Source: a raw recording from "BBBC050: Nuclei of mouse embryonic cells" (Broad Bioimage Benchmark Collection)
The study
The collection holds 3D fluorescence time-lapses of 15 live early mouse embryos, published as a benchmark for nucleus segmentation. Eleven embryos carry H2B-mRFP1 (IX71 microscope) and four H2B-mCherry (CV1000); "train" and "test" name these two sets, not treatments.

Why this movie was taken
It is one recording of the H2B-mRFP1 set, not chosen for any event. It follows one preimplantation embryo, with no recorded treatment or stimulus. Grey is histone H2B-mRFP1, which marks chromatin, including that of any polar bodies; cell outlines are not labelled. Each frame is a maximum projection of 51 planes 1.75 µm apart (20x oil lens), so nuclei at different depths can overlap. Field 112 x 111 µm, 0.2 µm per pixel (0.8 µm raw, enlarged 4x). There are 11 frames, 8 h 20 min apart, from 0 to 83 h 20 min after imaging began; times are inferred from file names and the 10 min acquisition interval. Age at the first frame is unknown. Whole divisions and movements can fall between frames, and single nuclei cannot be tracked reliably. Contrast is fixed with gamma 0.55, the brightest spots clip, and there is no registration or bleaching correction.

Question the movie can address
How do the number, size, shape, brightness and arrangement of the labelled nuclei compare from frame to frame?

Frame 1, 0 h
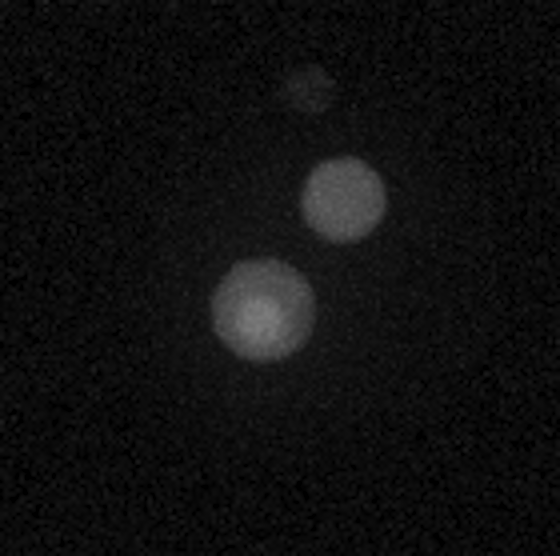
A mouse embryo before implantation lives on maternal stores at first, switches on its own genome mainly at the two-cell stage, and divides without growing, so each cleavage makes smaller cells. In mouse embryos generally, these cells compact around the eight-cell stage and sort into outer trophectoderm and an inner cell mass, and a fluid-filled cavity then forms. H2B-mRFP1 is built into nucleosomes, so it reports where chromatin is and how condensed it is, while cytoplasm and membranes stay unseen. The recording follows how nuclei multiply, shrink and rearrange in this untreated embryo.

The embryo is probably still a one-cell zygote in interphase. It holds two smooth, round nuclei with decondensed chromatin, about 17 and 21 µm across and 27 µm apart in projection. That unequal, large pair fits two pronuclei that have not yet entered mitosis. The larger would usually be paternal, and the smaller, nearer the faint body, maternal. A two-cell embryo with unequal nuclei is not excluded, since cell borders are unlabelled.

The dim, roughly 10 µm body beyond the smaller nucleus is probably a polar body. The larger nucleus holds a round patch about 8 µm wide and twice as bright as its surroundings. Two of three sister embryos show a similar patch in their larger nucleus, so it probably belongs to the pronucleus. Zygotic pronuclei normally gather one large nucleolar precursor body (PMC6101414); labelled histone in or around it is my guess. A polar body at another depth is less likely, since it would have to outshine the pronucleus and the visible one is far dimmer. The next division should tell: two nuclei would support a zygote, four a two-cell start.

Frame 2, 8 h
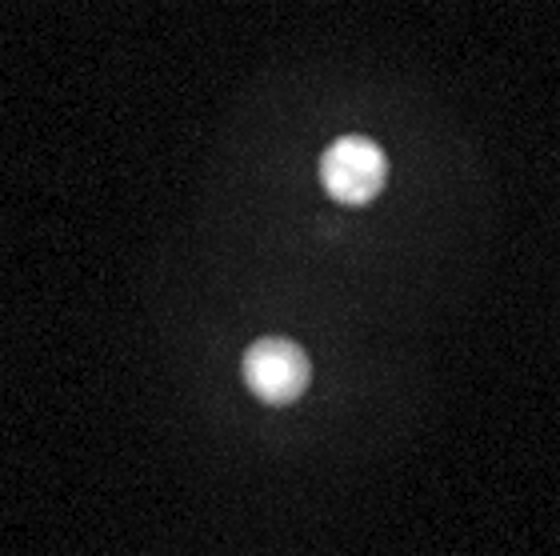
The zygote has probably completed its first mitosis and is now a two-cell embryo in interphase. The unequal pair has given way to two matching round nuclei, each about 13–14 µm across and 43 µm apart, instead of 27 µm. Pronuclei would be expected to draw together before mitosis, so the wider spacing and equal size fit sister nuclei in separate blastomeres and favour the zygote reading, though the division itself fell between frames. It was probably recent: the nuclei are still small and bright, and at this time point three sister embryos are in, or just leaving, a first mitosis with condensed chromatin.

H2B-mRFP1 is much brighter. Smaller nuclei concentrate the same chromatin, but brightness scaled by nuclear volume is still at least about twice that of the pronuclei, so the embryo has probably also incorporated more labelled histone. One nucleus now shows several dense patches, probably chromatin clustering as nuclei reorganise after mitosis. The other has one bright centre, probably dense chromatin too; the dim polar body could not add such brightness by overlapping.

The faint outlying body is gone from its earlier place. A dim smudge between the nuclei might be that polar body, moved or rotated with the embryo.

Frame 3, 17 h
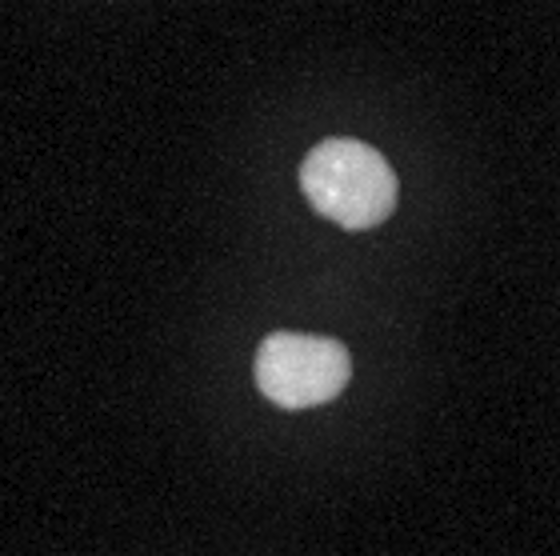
The embryo is probably still in its second cell cycle, well into two-cell interphase. No net division shows: two nuclei remain, and in mouse embryos generally this cycle lasts about 20 h, much of it in G2. The nuclei have instead swelled from about 13–14 µm to roughly 16–20 µm across, as expected when sister nuclei import protein, decondense and replicate DNA after mitosis.

H2B-mRFP1 is dimmer and more even, so the chromatin is less concentrated. The nuclei have more than doubled in volume while brightness fell by only about a quarter, so each probably holds more labelled histone than at 8 h, perhaps 1.5–2 times as much. That suits continued incorporation during replication, though replication itself is not reported. The large dense patches have dispersed, leaving two small foci in one nucleus, possibly heterochromatin clusters. Such opening would suit the major genome activation known at this stage, but transcription is not reported here.

Both nuclei have lost their roundness and are flattened on the sides facing each other, perhaps from cytoskeletal forces or nearby cell contact. They lie about 39 µm apart, but embryo rotation could account for that. No polar body is distinct.

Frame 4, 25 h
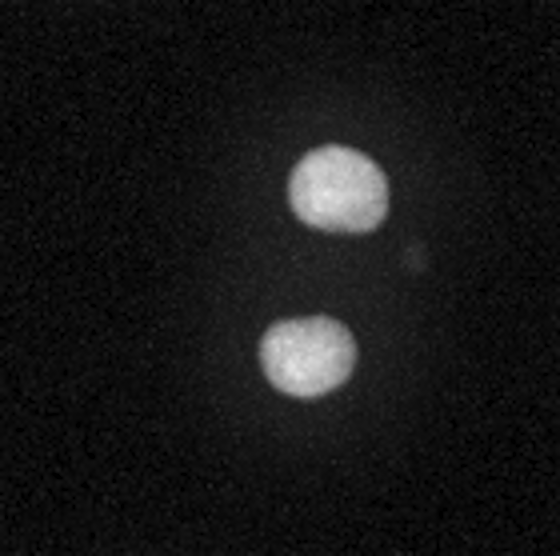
The embryo is still a two-cell in interphase, probably in the long G2 that ends this cycle. It has the same two nuclei, each still about 16–20 µm across, so the earlier swelling has levelled off, as expected once import and DNA replication are largely done. Having probably divided between 0 and 8 h, it has spent at least 17 h at this stage, and up to 25 h. That fits a cycle of about 20 h or somewhat slow culture; a two-cell block is possible but not shown.

Neither nucleus shows the compact chromosomes of mitosis. H2B-mRFP1 brightness has changed little. The two sharp foci have given way to broader, slightly denser areas, which could be chromatin rearrangement or just rotation. Both nuclei remain mildly flattened.

The nuclei lie about 34 µm apart rather than 39 µm, from nuclear movement or embryo tilt. A faint body, about 6 µm across, beside the gap between them is probably a polar body in the cleft between blastomeres.

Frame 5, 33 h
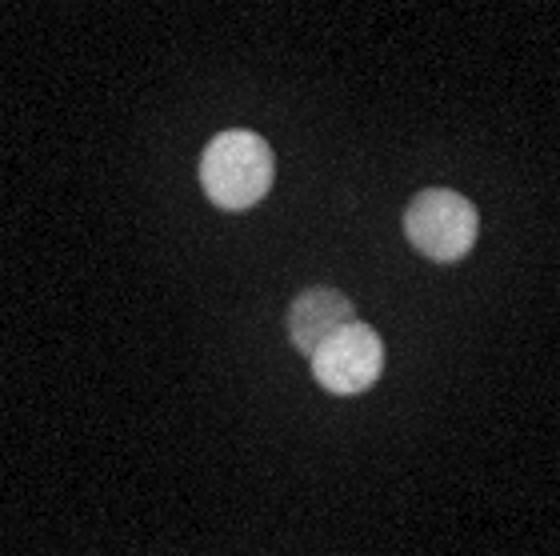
Both blastomeres divided between 25 and 33 h, so the embryo is now at the four-cell stage and a two-cell block is ruled out. Four nuclei replace two, two of them overlapping in projection. If the first mitosis fell between 0 and 8 h, the two-cell stage lasted about 17–33 h, compatible with the usual 20 h or so.

All four are round, with smooth edges and fairly even H2B-mRFP1, so they have re-formed and decondensed into interphase. They measure about 14–16 µm across, against 16–20 µm before, roughly half the volume each. This fits nuclear size scaling down as cleavage shares the cytoplasm without growth.

The overlapping pair need not be sisters: they may lie at different depths, as in the tetrahedral packing common in mouse four-cell embryos. The dimmer one is probably deeper, its light scattered by the embryo, though less labelled histone is possible. The polar body is no longer distinct.

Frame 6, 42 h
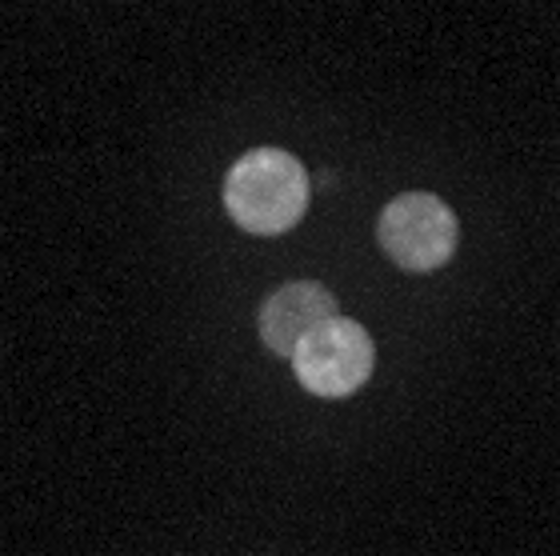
The embryo is still at the four-cell stage, and its nuclei are growing through interphase. Four nuclei remain in much the same arrangement, so no division was completed in this interval. They have swelled from about 14–16 µm to 16–18 µm across, roughly 30–50% more volume, while H2B-mRFP1 has dimmed. This repeats the two-cell pattern: nuclei importing protein and spreading their chromatin, probably with replication. Bleaching may add to the dimming.

The chromatin is now more patterned. One nucleus of the overlapping pair has a dark spot about 5 µm wide bordered by dense patches, and another has a dim centre. These are probably nucleoli, which exclude most chromatin, with heterochromatin around them. In mouse embryos generally, nucleoli are maturing at this stage.

The outer nuclei appear closer, with one pair now 31 µm apart instead of 42 µm, from movement or embryo rotation. A very faint body beside the largest nucleus may be a polar body.

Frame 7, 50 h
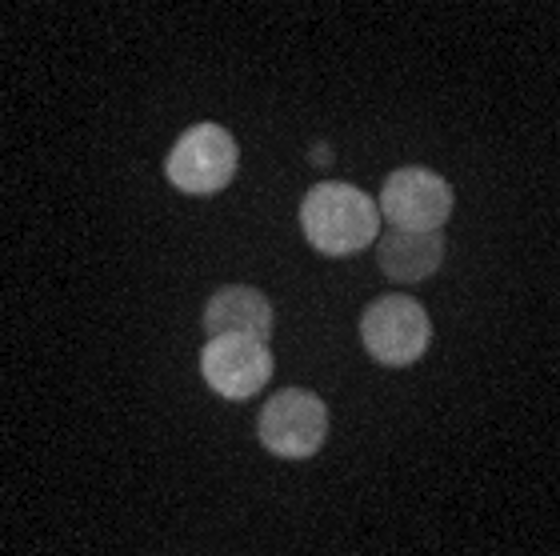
All four blastomeres completed mitosis between 42 and 50 h, bringing the embryo to the eight-cell stage: eight nuclei replace four, two of them partly hidden beneath brighter neighbours. The divisions fell within one 8 h interval, so the cells are still roughly synchronous. The four-cell stage lasted about 9–25 h, compatible with the usual 10–14 h or so.

All eight have decondensed into interphase. They measure about 14–16 µm across, against 16–18 µm before, and H2B-mRFP1 is fairly even, with no dark nucleolar spot as distinct as at 42 h. Nucleoli are dismantled at mitosis and may still be rebuilding, or may simply be masked in projection.

The nuclei spread more widely, up to 56 µm apart, around an emptier centre, as expected if each sits in its own outer blastomere. Compaction usually follows at this stage, but cannot be judged without cell outlines. A faint 5–6 µm body apart from the nuclei is probably the polar body suspected at 42 h.

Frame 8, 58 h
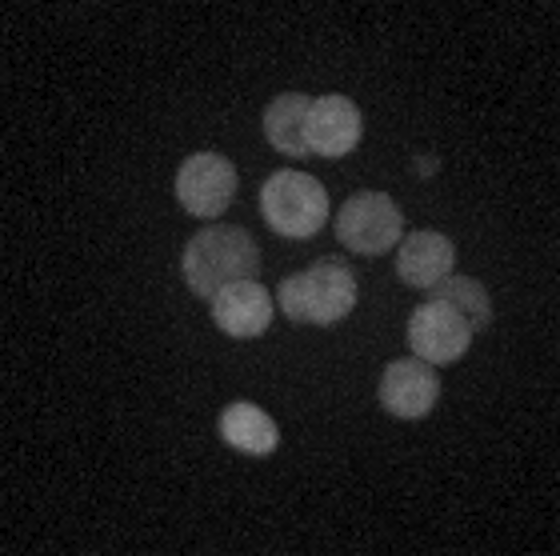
Most of the eight blastomeres divided between 50 and 58 h, and the embryo is now close to the 16-cell stage. About 14–15 nuclei can be separated, some only as dim or partial outlines. One large, dim nucleus, about 15 µm across, could be an undivided eight-cell nucleus or two overlapping ones, so it is unclear whether the round is complete. The eight-cell stage lasted less than about 16 h in cells that divided, which does not set it apart from a usual cycle of 10–14 h or so.

Most nuclei are round, decondensed and about 12–14 µm across, continuing the scaling with cell volume. One has a dark, probably nucleolar, centre ringed by denser chromatin, suggesting a nucleolus well re-formed in that cell. H2B-mRFP1 is nevertheless dimmer. Scaled by nuclear volume, each nucleus carries roughly half the label of an eight-cell nucleus, as expected if a nearly fixed labelled pool is split between daughters and diluted by unlabelled histone; bleaching may add a little. One compact, oval, brighter nucleus apart from the rest may have recently left mitosis or be squeezed in a flattened outer cell.

A cluster of two or three nuclei occupies the formerly empty centre. This division typically yields the first inner cells, but these could be outer cells seen through the projection. The solitary faint body persists without dividing, supporting a polar body.

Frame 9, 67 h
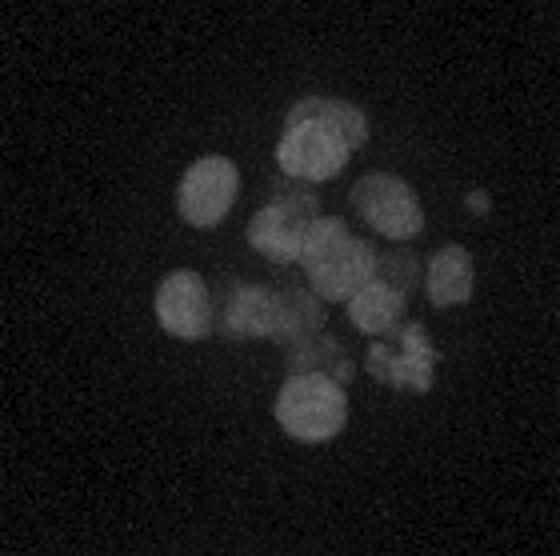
The embryo is probably now a complete 16-cell morula, with its next round of division beginning. About 16–17 nuclei can be made out, with several estimated from dim overlaps, so no full doubling followed 58 h. One outer cell holds ragged, lobed chromatin with projecting arms instead of a smooth nucleus. This best fits chromosomes condensing in late prophase or prometaphase; a fragmenting, dying nucleus is less likely but not excluded. A fainter, irregular nucleus beside it may be similar, or simply deep. Most others remain in interphase, so divisions are probably losing synchrony.

The nuclei are also sorting into a periphery and a crowded centre, where several now overlap. Some are probably inner cells, although depth is lost. Several peripheral nuclei have become oval, about 10–12 by 12–14 µm, as expected if compacted outer cells are flattening; trophectoderm fate is not reported here. No obvious nucleus-free region suggests a large cavity. The small, solitary polar body persists at the margin.

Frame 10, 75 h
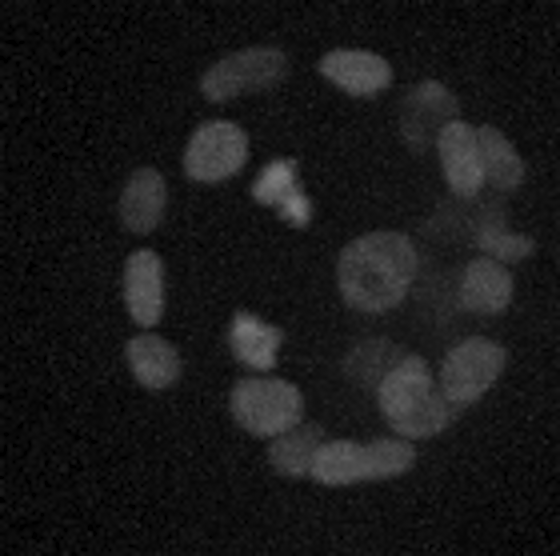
The embryo has probably become an early blastocyst, forming its cavity between 67 and 75 h. The crowded morula has opened into a ring of nuclei around a largely nucleus-free region, and the nuclear array has widened from about 63–69 to 83–88 µm. In mouse embryos generally, outer cells pump ions inward, water follows, and tight junctions retain the fluid; none of this is labelled here.

Many rim nuclei are now flattened along the surface, some about 8 by 15 µm, as expected in stretched trophectoderm. The 16 µm round nucleus with a dark, probably nucleolar, spot may be a similar cell seen face-on. Dim, overlapping nuclei opposite the empty region may include the inner cell mass, but depth is lost.

About 22–25 nuclei are distinguishable, so the 16-to-32-cell round is well under way. Two bright, compact, jagged figures, about 30 µm apart, are probably separate cells in prometaphase or metaphase; dying nuclei are possible. The ragged chromatin seen at 67 h cannot be followed, and the polar body is no longer distinct.

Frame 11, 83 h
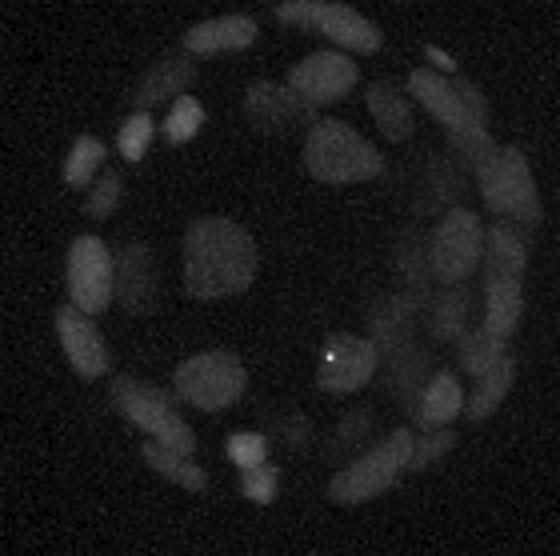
The embryo is now probably an expanding blastocyst: its wider ring and still largely nucleus-free interior support the cavity inferred at 75 h. The nuclear array has grown from 83–88 to at least 98–101 µm, roughly 50% more volume if near-spherical. Continued ion pumping and water entry would explain this, stretching the outer epithelium. Rim nuclei remain thin along the surface, and a dim 15 by 17 µm nucleus over the cavity is probably a flattened trophectoderm nucleus seen face-on.

About 36–42 nuclei are distinguishable, so some cells have probably passed the 32-cell stage. The jagged figures have gone; two close pairs of compact, brighter nuclei, each about 7–10 µm long, are probably sisters just out of mitosis, though neither can be traced to those figures.

The inner cell mass probably lies among crowded, dim nuclei along one side. A 3 by 7 µm sliver outside the ring may be a polar body. A single intense point over one nucleus is only about 1 µm wide, close to one camera pixel, so it is probably a detector artefact and is not evidence of a dying nucleus.

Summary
A preimplantation embryo divides without growing, so successive cleavages share the same cytoplasm among smaller cells with smaller nuclei. H2B-mRFP1 shows this as a probable zygote with two unequal pronuclei (0 h) became a two-cell embryo (8–25 h), a four-cell (33–42 h), an eight-cell (50 h) and then a roughly 16-cell morula (58–67 h). Three sister embryos, in or just leaving a first mitosis at 8 h, support the zygote reading. Early divisions were nearly synchronous; by 67 h probable mitotic chromatin lay among interphase nuclei. Between divisions, nuclei probably imported protein and swelled.

From 58 to 67 h the nuclei sorted into a periphery and a crowded centre. By 75 h a nucleus-free region had opened, probably the blastocyst cavity; one sister opened a similar space by then, while two had not by 83 h. In mouse embryos generally, outer cells pump ions inward, water follows and tight junctions retain it. By 83 h the nuclear array was about 100 µm wide, its rim nuclei were flattened like stretched trophectoderm, and crowded nuclei on one side probably included the inner cell mass. Compaction, cell fate and fluid transport were not labelled.

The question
The movie answers this partly. Number is clear early: two nuclei (0–25 h), four (33–42 h), eight (50 h). Overlap makes later counts estimates: 14–15, 16–17, 22–25 and 36–42 at 58, 67, 75 and 83 h. Nuclear diameter falls from 17–21 µm at 0 h to mostly 10–14 µm by 67 h, with swelling at 8–17 and 33–42 h; later flattening makes projected width a poor guide to volume. Shape goes from round to thin at the rim (75–83 h). Brightness rises by 8 h and then generally declines. Scaled by nuclear volume, label per embryo still rises to 17 h, then falls only by about a quarter to a third by 50 h while label per nucleus drops about fivefold, so most of that fall is sharing among more nuclei. Arrangement goes from scattered to crowded (67 h) to a ring (75–83 h), without reliable depth or lineage.

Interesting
First, the two-cell nuclei lost their roundness and stayed mildly flattened, most clearly on facing sides at 17 h, whereas the four-cell nuclei were round. This is not constant for the stage: one sister had similarly elongated two-cell nuclei, and two had nearly round ones. The cytoskeleton or cell contact may load them. The shape is clear, the cause a guess; imaging actin and membranes, then separating blastomeres or perturbing actin, would test it.

Second, H2B-mRFP1 was dim in the pronuclei, brighter in the two-cell nuclei and much dimmer by 83 h, except in compact nuclei. A limited labelled pool may be incorporated up to about 17 h and then split between daughters and diluted by replication; the roughly halved label per nucleus between 42 and 50 h, and again by 58 h, fits this. I am moderately sure, as these are estimates from projections and bleaching, compaction and depth also contribute. Total nuclear intensity in 3D, with reduced-exposure controls, would separate these.

Third, a sliver outside the ring at 83 h could be the small solitary body of 67 h, a polar body squeezed against the zona pellucida by the expanding blastocyst. Confidence is low because continuity is lost at 75 h. The 10 min stacks, plus a zona label, could test it.

